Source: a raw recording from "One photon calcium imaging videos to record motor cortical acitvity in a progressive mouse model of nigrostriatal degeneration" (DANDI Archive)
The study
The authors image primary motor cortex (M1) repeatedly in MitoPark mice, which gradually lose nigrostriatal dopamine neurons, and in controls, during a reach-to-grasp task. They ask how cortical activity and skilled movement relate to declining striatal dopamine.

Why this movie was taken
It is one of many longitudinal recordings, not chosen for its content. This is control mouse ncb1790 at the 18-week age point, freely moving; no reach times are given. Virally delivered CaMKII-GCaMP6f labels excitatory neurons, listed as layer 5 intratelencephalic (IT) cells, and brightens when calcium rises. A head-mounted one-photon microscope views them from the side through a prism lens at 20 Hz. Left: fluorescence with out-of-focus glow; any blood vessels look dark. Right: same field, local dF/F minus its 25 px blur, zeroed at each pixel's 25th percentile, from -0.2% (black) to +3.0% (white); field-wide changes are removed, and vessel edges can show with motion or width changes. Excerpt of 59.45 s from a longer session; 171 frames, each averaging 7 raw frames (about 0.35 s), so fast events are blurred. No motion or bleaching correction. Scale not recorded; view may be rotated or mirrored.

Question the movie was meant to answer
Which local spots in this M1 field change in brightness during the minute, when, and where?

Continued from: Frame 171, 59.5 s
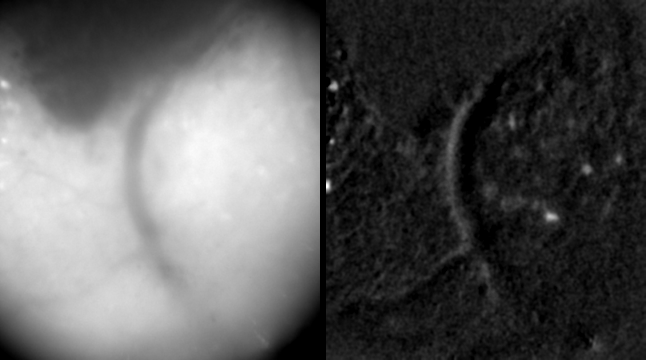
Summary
In this control M1 field, excitatory neurons (listed as layer 5 IT) fire in sparse, rapidly changing groups. Spiking admits calcium, which brightens GCaMP6f; the signal fades as spiking slows and calcium clears. Shared cortical or thalamic input and recurrent IT connections could recruit these groups, but the movie does not show which. Quiet tissue need not be silent: in population imaging of visual cortex most one- and two-spike events went undetected (PMC8060029).

Small ensembles alternated with lulls near 6.6, 10.8 and 40.9 s. Activity passed to the near side of the vessel by 21.0 s, then largely back across it by 24.5 s. Some neurons outlasted their groups: a lower cell stayed raised from about 26 to 32 s. Both sides were active together around 35.3 s. The strongest co-recruitment built from 41.6 s, peaked at 44.1-44.4 s and collapsed to a far outer cell, intense from 44.4 to about 51 s and barely detectable by 55.3 s. A last group ignited by 57.0-58.1 s. Several members were repeat participants: its lower cell was the one from 26-32 s and had also risen near 7.3 s, and a cell at the near-side margin was bright in most of the large episodes. Meanwhile the tissue shifted back and forth by less than a spot's width, giving the vessel reversing paired edges.

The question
The movie answers this partly. It clearly shows where and when the stronger spots change: most lie across the vessel, including the outer and inner cells at 24.5 s, the lower cell at 26-32 s, the broad group at 43.4-44.4 s, the far outer cell at 44.4-53 s and the final group from 57.0 s. On the near side, the margin cell is bright at about 7-9, 11-18, 41.5-50, 53-55 and 57-59.5 s, and other spots are prominent at 21.0-21.3, 24.5, 33.9-35.3 and 38.8 s. Frames with weak flanks, such as 37.4 and 43.4 s, are the best evidence. Vessel edges at 0.0, 34.6, 39.9, 56.0 and 59.5 s mostly reflect tissue shift, making weak spots there doubtful. Cell identity, exact onsets, field-wide changes and links to reaching remain unresolved.

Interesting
1. Single neurons kept calcium high for about six to ten seconds while neighbours fell quiet. This could be persistent firing driven by input or intrinsic excitability; slow calcium clearance is an alternative. Local signals lasting over six seconds also occur in this mouse's 16-week recording and in two other control mice, so they are not peculiar to this session. I am confident of the duration, less so of the cause. Combined electrophysiology and imaging, with synchronised behaviour video, would test it.

2. The near-side margin cell and one outer cell across the vessel, almost the full field apart, rose and fell together through the minute (correlation about 0.9). Common input is the simplest reading; stray light within the prism is an alternative. Neighbours can also separate: near-side spots that brightened together at 33.9 s then diverged, and one of the pair at 38.8 s had been active alone at 24.5 s, favouring separate cells. My confidence is moderate. Motion-corrected traces over the whole session and two-photon structural imaging would test this.

3. Thin processes pointed from several active cells toward the upper border, at 0.7-1.0, 26.2, 39.5-43.4, 45.8 and 58.1-58.8 s. They could be apical dendrites, placing pia on that side; in layer 5 cells of visual cortex, dendritic trunk and soma calcium rise together (PMC6974354). My confidence is moderate: displacement can create streaks, but the one at 42 s appeared with almost no shift. Histology to establish orientation, and fast two-photon imaging of soma and dendrite together, would test this.

